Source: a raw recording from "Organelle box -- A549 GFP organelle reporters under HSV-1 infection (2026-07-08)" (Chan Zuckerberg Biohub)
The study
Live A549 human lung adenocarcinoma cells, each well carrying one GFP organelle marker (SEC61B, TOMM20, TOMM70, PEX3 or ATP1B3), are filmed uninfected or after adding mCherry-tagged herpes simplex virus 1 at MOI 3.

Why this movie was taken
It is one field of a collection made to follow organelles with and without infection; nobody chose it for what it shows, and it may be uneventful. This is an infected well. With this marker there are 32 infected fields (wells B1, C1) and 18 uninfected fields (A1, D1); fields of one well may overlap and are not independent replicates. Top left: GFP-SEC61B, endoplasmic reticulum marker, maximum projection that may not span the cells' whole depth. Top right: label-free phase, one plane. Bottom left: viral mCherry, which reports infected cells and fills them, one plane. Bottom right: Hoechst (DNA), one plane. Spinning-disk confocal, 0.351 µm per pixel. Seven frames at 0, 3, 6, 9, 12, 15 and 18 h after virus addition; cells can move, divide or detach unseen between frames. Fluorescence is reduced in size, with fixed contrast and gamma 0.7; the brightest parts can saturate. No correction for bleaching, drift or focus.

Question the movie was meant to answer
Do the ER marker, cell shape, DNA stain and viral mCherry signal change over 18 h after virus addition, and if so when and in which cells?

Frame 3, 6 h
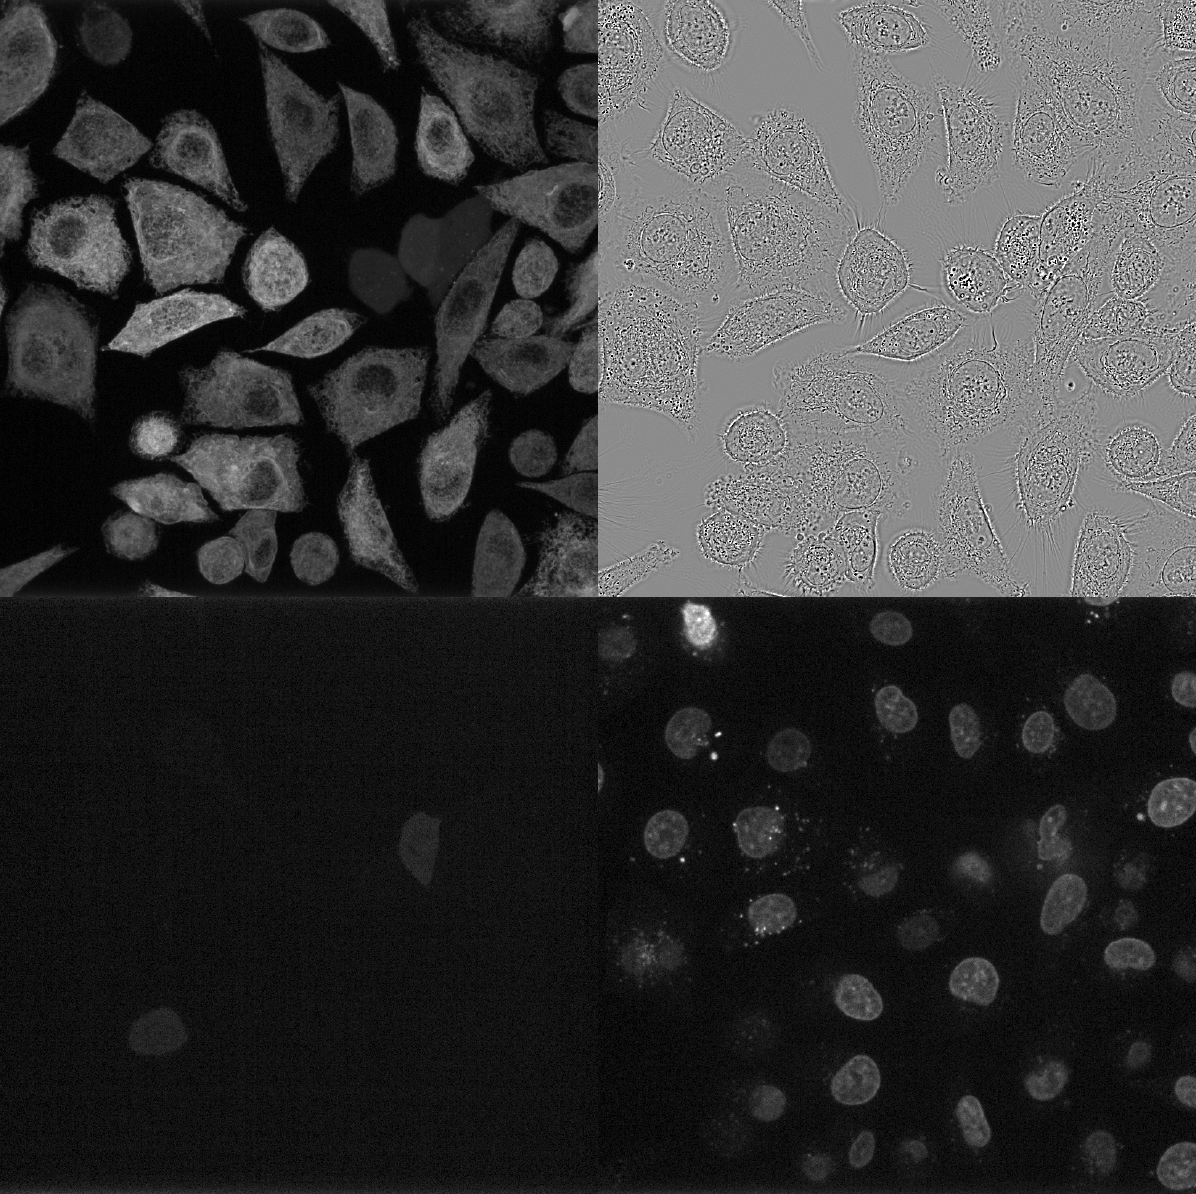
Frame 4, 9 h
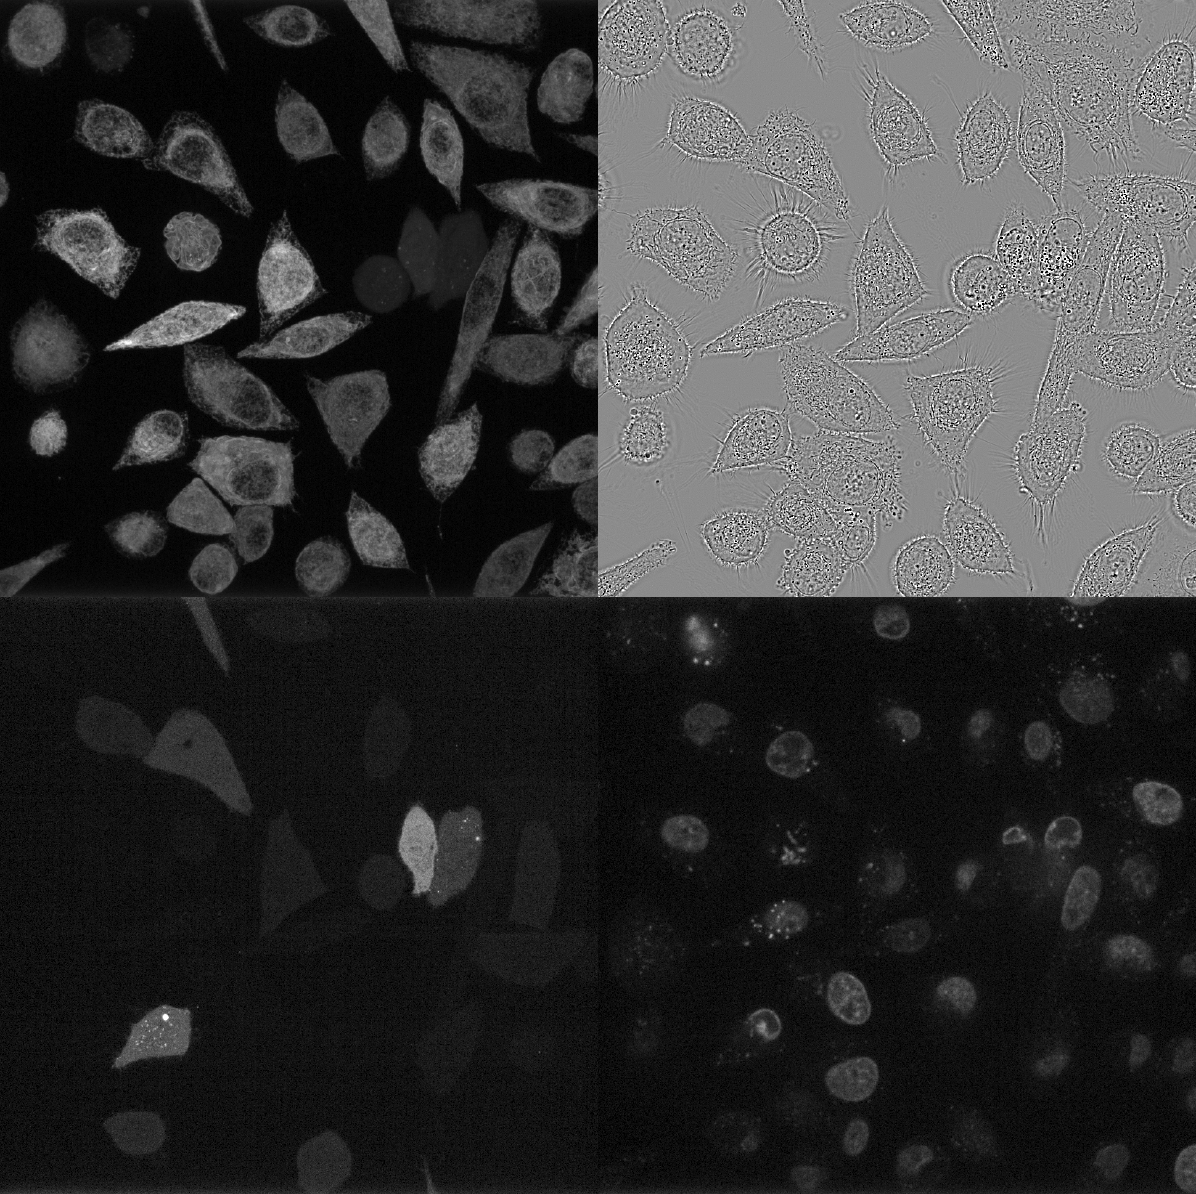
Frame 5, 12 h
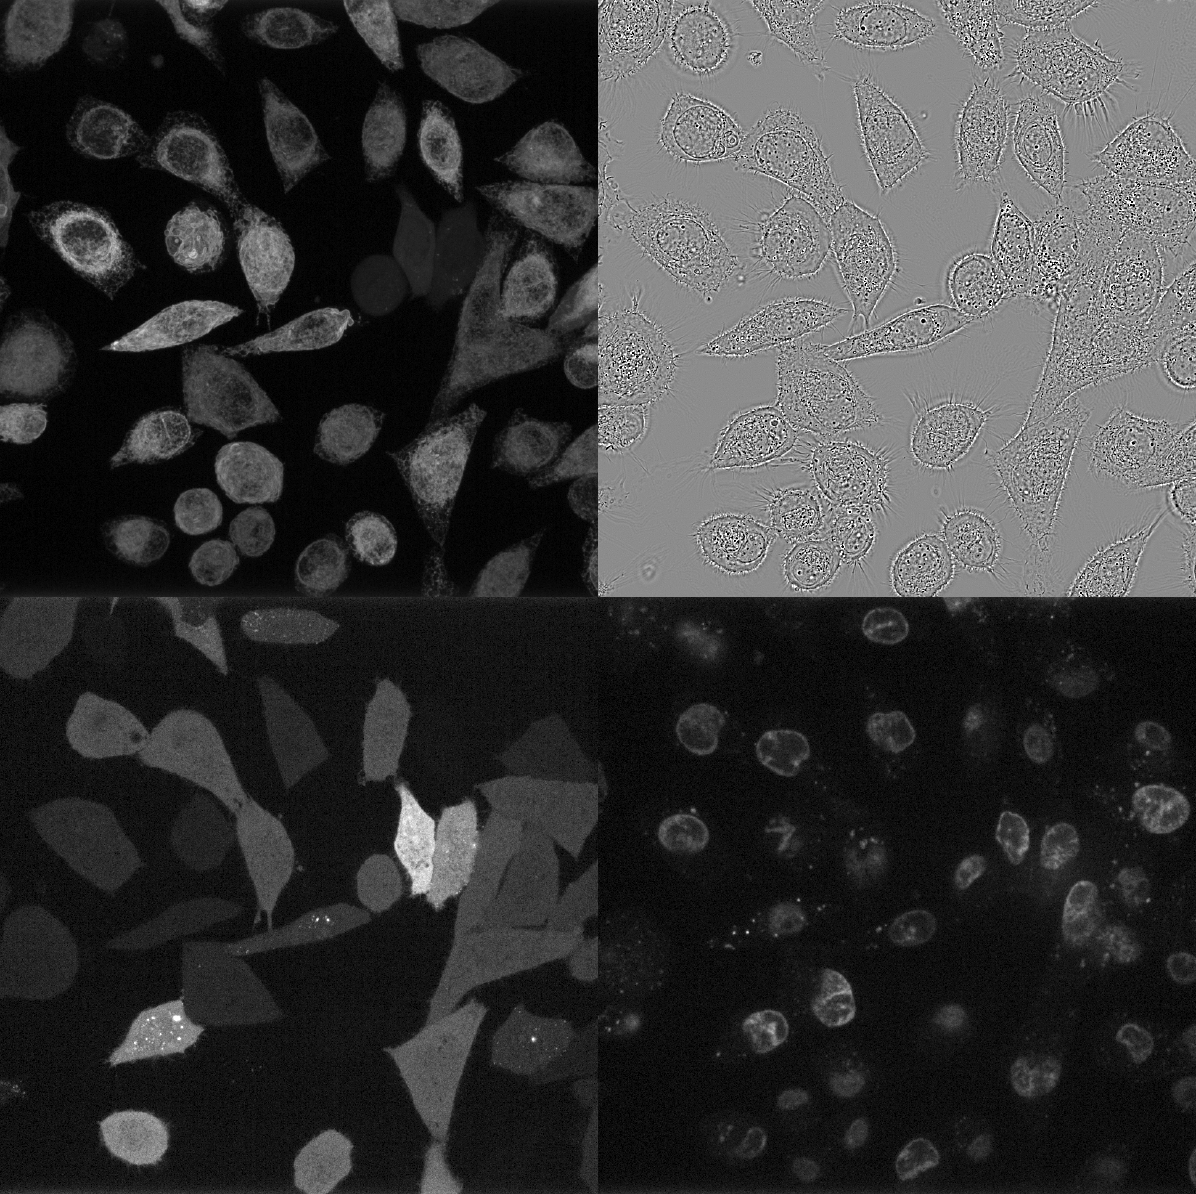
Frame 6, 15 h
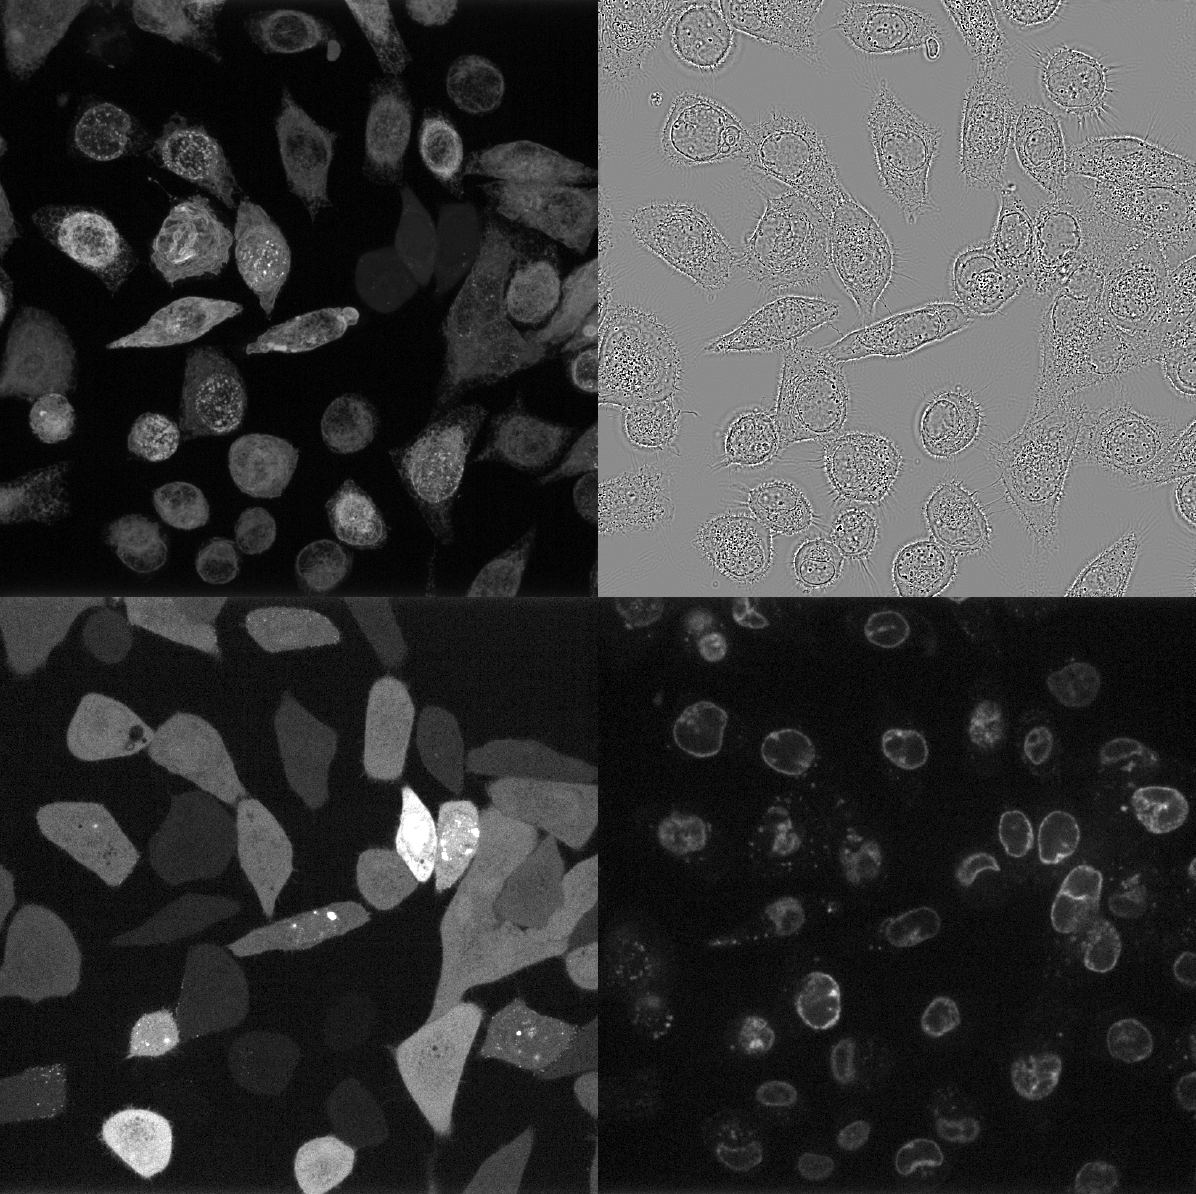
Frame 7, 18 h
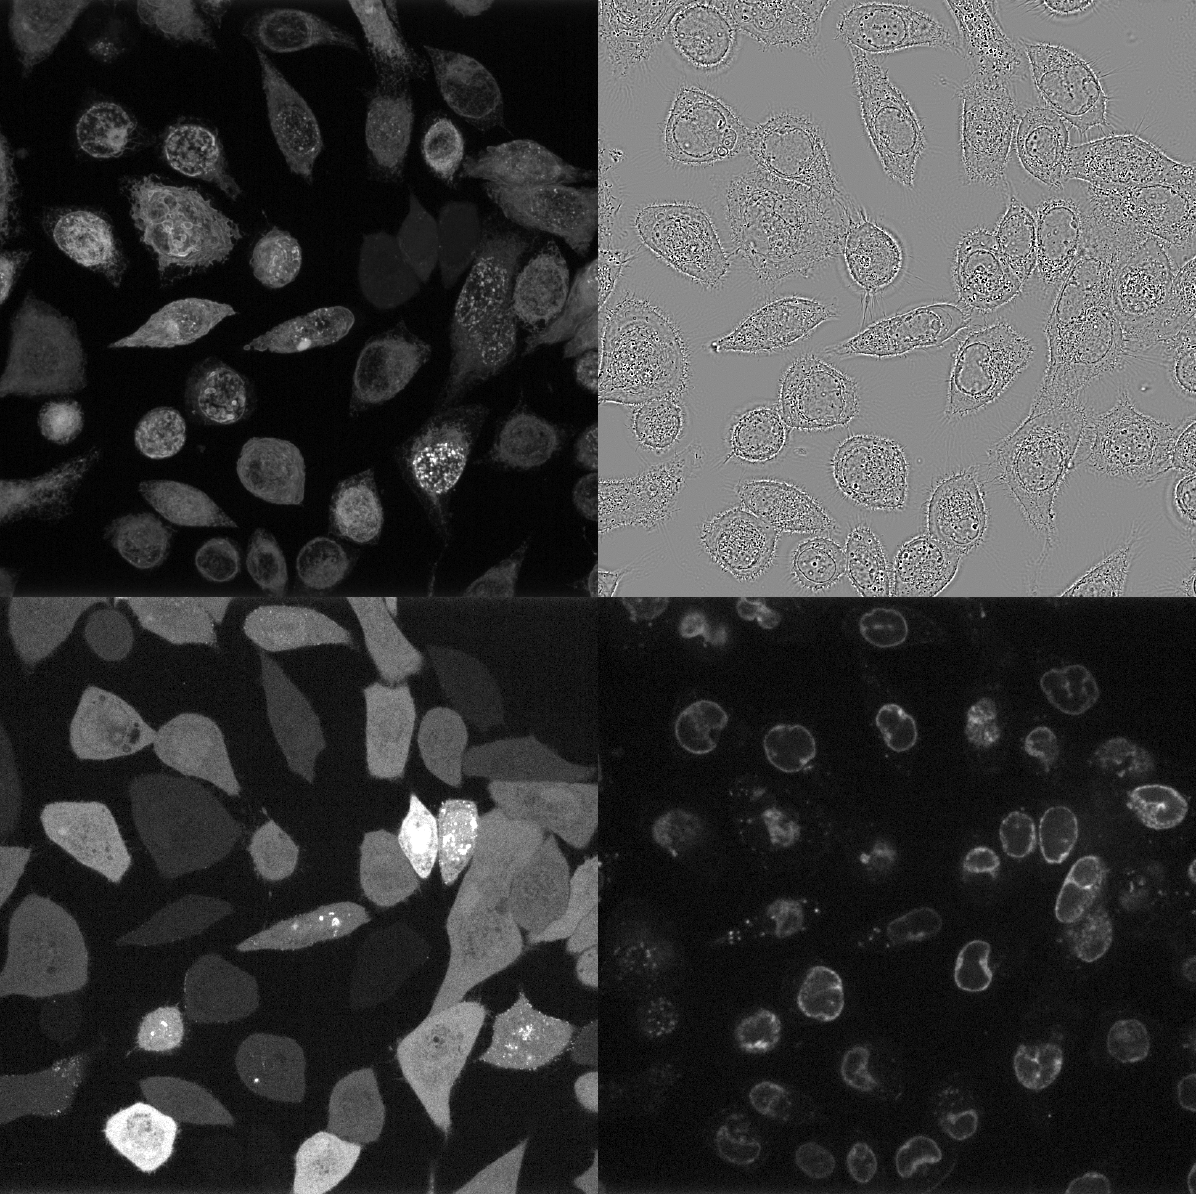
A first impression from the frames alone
SEC61B gathers into coarse, intense specks confined to the nuclear area, growing stronger between 15 and 18 h. Seen: the ER marker is fairly even over this cell at 12 h, finely speckled at 15 h, and concentrated in fewer, brighter specks over the nucleus at 18 h while the peripheral ER stays dim. The uninfected fields examined lack such specks. Known: HSV-1 capsids bud through the inner nuclear membrane, and infection can fold or multiply nuclear membranes. Inference: SEC61B membrane may be piling into nuclear-envelope infoldings or perinuclear stacks. The apparent change from fine to coarse also fits reporter clustering. The maximum projection cannot say whether the specks lie inside, on or above the nucleus.

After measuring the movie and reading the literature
Herpes infection gathers ER marker into nuclear specks
By 18 hours after herpes simplex virus was added, a protein normally spread through the endoplasmic reticulum had gathered into bright specks over 30 of 71 nuclei in four infected fields, and over none of 52 nuclei in two uninfected fields.

What cannot be tested here comes first: the movies hold a maximum projection of one ER protein, so whether the specks lie in, on or above the nuclear envelope, and whether they are extra membrane, is open.

The specks themselves are real. In the triangular cell the ER marker is an even net at 12 h, finely grained at 15 h, and at 18 h is drawn into bright specks that fill the nuclear outline. The grain index triples, and fixed-contrast peaks go from 24 to 60 over the nucleus and from 33 to 3 over the rest of the cell. The specks ignore the Hoechst pattern, the brightest mCherry object has smooth GFP, and neighbours in the same frame stay smooth. Some peaks saturate at 18 h.

The first reader understated how common this is. Nuclei with at least 12 specks number 0/77 at 0 h, 8/67 at 12 h, 22/67 at 15 h and 30/71 at 18 h in four infected fields from two wells; uninfected fields give 0/52 at 18 h and 7/305 over all times. Not all infected cells respond: 41/71 fall below the cut.

Is it nuclear? Without selecting cells, specks are denser over the nucleus than in the cytoplasm in 41/63 infected nuclei at 18 h, against 16/52 uninfected. Against this, 8/43 speck-positive nuclei have more outside, and an earlier test was equivocal (27/52). Retraction alone does not explain it: 0/22 retracted uninfected cells against 27/59 infected, and 8/30 spread infected cells still have specks. But specks are commoner in retracted cells, and few uninfected cells retract strongly.

I favour build-up of membrane at the nuclear envelope, about 55%, because timing is late and specks are densest at the nuclear rim. ER pressed onto the outer face (22%) and clustering of the tagged protein (15%) remain. The reader's infoldings or stacks are neither shown nor excluded. The projection cannot make specks only in infected fields, but it can flatten different depths onto one outline.

The nearest paper opened shows HSV-1 drawing ESCRT-III puncta to the nuclear rim, and nuclear-membrane invaginations when ESCRT-III is depleted (PMC6107581). Another found calnexin, also an ER protein, not shifted to the envelope, though early in infection, which counts against a general ER shift. What is left as new is the live time course of SEC61B specks with no knock-down, within an open-access search that matches titles and abstracts. The record has no paper.

Next: read the archive's own GFP z-stacks, then stain lamin, UL34 and a second ER protein.

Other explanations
1) ER pressed on the outside of the nucleus (outer membrane or juxtanuclear ER) as the peripheral ER collapses. About 22%. For: peripheral ER dims, cells retract; the projection cannot separate layers; 8/43 speck-positive nuclei have more specks outside. Against: match to the nuclear outline in the focal cell.
2) Reporter clustering or aggregation without extra membrane. About 15%. For: compact very bright specks, in a subset of infected cells. Against: nuclear placement; 0/52 uninfected nuclei with the same reporter at 18 h, which does not exclude stress-induced clustering.
3) Intranuclear specks cut off from the envelope. About 5%. For: they fill the outline. Against: rim enrichment; SEC61B is a membrane protein.
4) Cell retraction or death as sole cause. About 3%. Tested by the share of empty space round the nucleus: above 0.3 empty, 0/22 uninfected (all times) against 27/59 infected at 18 h; above 0.5, 0/5 against 22/41; spread infected cells still 8/30. For: specks are commoner in retracted than spread infected cells (22/41 against 8/30), so retraction may contribute; few uninfected cells are strongly retracted.
5) Bleed-through, focus or saturation. Under 2%. Maximum projection cannot create infection-dependent specks by itself, but can lay specks above, below or inside the nucleus on one outline; this is the main limit on place.

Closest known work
NEAREST: PMC6107581 (opened by passages). HSV-1 in HeLa, 22 h: CHMP4B-EGFP goes to puncta at the nuclear rim, associated with lamin A/C and not with calnexin; ESCRT-III depletion gives punctate UL34/lamin patches and inner-membrane invaginations. Same: virus, late timing, punctate nuclear membrane. Differs: fixed cells, no SEC61B, and the patches need depletion. Left as new: a live time course of an ER protein gathering into nuclear specks with no knock-down.
PMC8146395 (opened by passages): review; large INM invaginations with Us3 loss or p32, CD98hc, β1 integrin knock-down.
PMC6681629 (opened by passages): Us3-null HSV-1 makes folds and invaginations of nuclear membranes by EM; gK at nuclear rim.
PMC6406291 (opened by passages): VAPB rises slightly at the nuclear envelope; calnexin NE:ER ratio unchanged. Closest test of an ER protein; does not support a general ER shift, though earlier in infection.
PMC12548478 (opened by passages): KSHV increases nucleoplasmic reticulum; states HSV-1 NEC causes lamin-positive intranuclear protrusions.
PMC4664973 (abstract only): HCMV inner-membrane infoldings by FIB/SEM.
PMC7948757 (searched for ER terms only): HSV-1 organelle time course; no passage describing this.
PMC5587084 (opened by passages): Sec61β-GFP as ER mobility reporter; not infection.

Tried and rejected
Grain index against a perinuclear ring: the ring holds reticular ER and cell edges and scores high everywhere, not discriminating. Local-ratio band test: equivocal, 27/52; replaced by one contrast for both compartments, 35/43 in selected nuclei and 41/63 without selection. Speck-Hoechst correlation: none. mCherry as predictor: speck-positive nuclei brighter at 18 h in B1_12, B1_4 and C1_2 but dimmer in C1_0, so no dose claim. Focal nuclear masks at 6-9 h unreliable (473-514 against 226-262 µm² later), not used. Searches for Sec61β or GFP-Sec61 in HSV-1 infection found no paper showing this. Not runnable here: z position, lamin/UL34, second ER protein, EM, virus mutants.

